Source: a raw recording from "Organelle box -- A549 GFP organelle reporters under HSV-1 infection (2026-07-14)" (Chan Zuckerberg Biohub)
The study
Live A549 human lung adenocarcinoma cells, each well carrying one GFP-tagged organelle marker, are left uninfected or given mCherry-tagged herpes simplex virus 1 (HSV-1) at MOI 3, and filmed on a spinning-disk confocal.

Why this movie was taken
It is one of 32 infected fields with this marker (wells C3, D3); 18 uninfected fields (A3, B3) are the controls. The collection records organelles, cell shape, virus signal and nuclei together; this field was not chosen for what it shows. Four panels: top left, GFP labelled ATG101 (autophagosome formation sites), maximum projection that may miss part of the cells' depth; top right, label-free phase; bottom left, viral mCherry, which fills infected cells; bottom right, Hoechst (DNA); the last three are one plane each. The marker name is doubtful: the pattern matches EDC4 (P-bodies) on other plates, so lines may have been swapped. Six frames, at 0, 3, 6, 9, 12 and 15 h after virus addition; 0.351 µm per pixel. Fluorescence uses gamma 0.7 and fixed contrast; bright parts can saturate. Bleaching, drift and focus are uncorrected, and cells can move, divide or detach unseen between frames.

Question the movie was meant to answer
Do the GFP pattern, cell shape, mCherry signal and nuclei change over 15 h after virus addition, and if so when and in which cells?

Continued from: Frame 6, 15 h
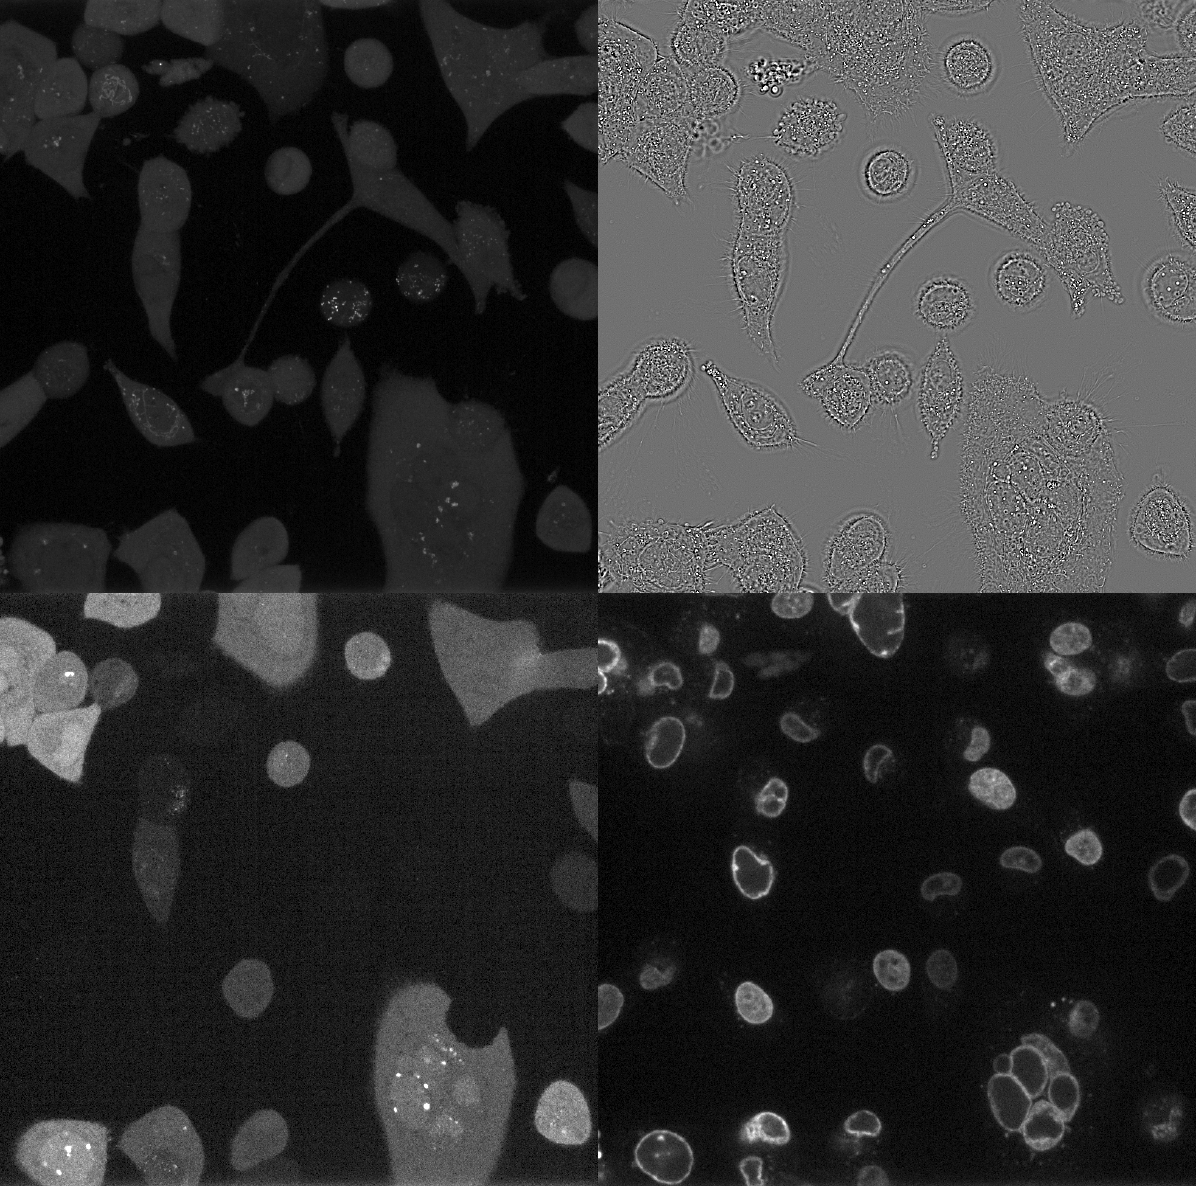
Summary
HSV-1 converts A549 nuclei into viral replication factories and reshapes the cells around them. At 0 h the cells were spread, mCherry-negative and mostly dotted with GFP puncta. By 3 h more than half the puncta had gone, but uninfected fields lost about 40 to 50% of theirs too. mCherry appeared in a few cells by 6 h and filled about a quarter, half and two-thirds of the cell-covered area at 9, 12 and 15 h. At 9 h several nuclei had chromatin-poor compartments or hollow centres with chromatin at the rim, as expected if viral replication compartments displaced host DNA (in other cells, PMC6832731). These compartments enlarged or merged through 15 h. One cell, binucleate from the start, gathered three more nuclei by 12 h, of which two cleared and one stayed textured, so fusion is likely; a second fusion by 15 h is possible but less certain. Meanwhile cells contracted, rounded or were lost from view, and their coverage fell from 75% to 37% of the field while three uninfected fields filled to about 87 to 97%. Timing varied between cells, plausibly because of differences in viral dose, entry or host state; single-cell work also finds wide variation (PMC10901367).

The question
Largely, except for GFP. mCherry answers clearly: absent at 0 and 3 h, in a few cells at 6 h, then widespread but uneven through 15 h, and never seen in two uninfected fields measured. Nuclei also answer well: a possible hint in one spread cell at 6 h, plainly remodelled at 9 h and more so later, mainly in cells that were or became mCherry-positive. Nuclei with rim-weighted DNA rose from about 5% to 40%, against 5% or less at 15 h in two uninfected fields. Cell contraction begins by 3 to 6 h and is tied to the infected wells, but it includes mCherry-dark cells with intact nuclei, so it does not mark which cells express the reporter. The early fall in GFP puncta is mostly shared with uninfected cells and should not be credited to HSV-1. Late clumps and perinuclear threads are a more promising infection-linked change, but they occur in bright and dark cells, were judged by eye, and the marker's identity remains unresolved.

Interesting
1. Of three textured nuclei sharing an outline with two hollow ones at 9 h, two had cleared by 12 h and one had not. Fusion may spread replication proteins or genomes to less advanced nuclei, though independent infection is possible and the third nucleus shows that sharing cytoplasm does not act uniformly. Fusion is likely, transfer uncertain. Mix two cytoplasmic labels, film every few minutes, and sequence the virus for syncytial mutations in gB or gK.

2. The large upper cell had a plainly remodelled nucleus at 9 h, when its mCherry was only just above background, and became bright at 12 and 15 h. The reporter may lag behind DNA replication, so dark cells are not necessarily uninfected. I am fairly confident of the order, in one cell. Stain ICP4 and ICP8 and compare them with mCherry.

3. The rounded central pair kept bright GFP clumps without hollow nuclei or clear mCherry through 15 h. Similar coarse-punctate cells exist in uninfected wells, so the clumps are probably a property of a cell variant. That variant might resist infection, or these two may have escaped or lagged by chance; this is speculative with two cells. Score many such cells, stain DCP1A and G3BP1, and track labelled incoming genomes.

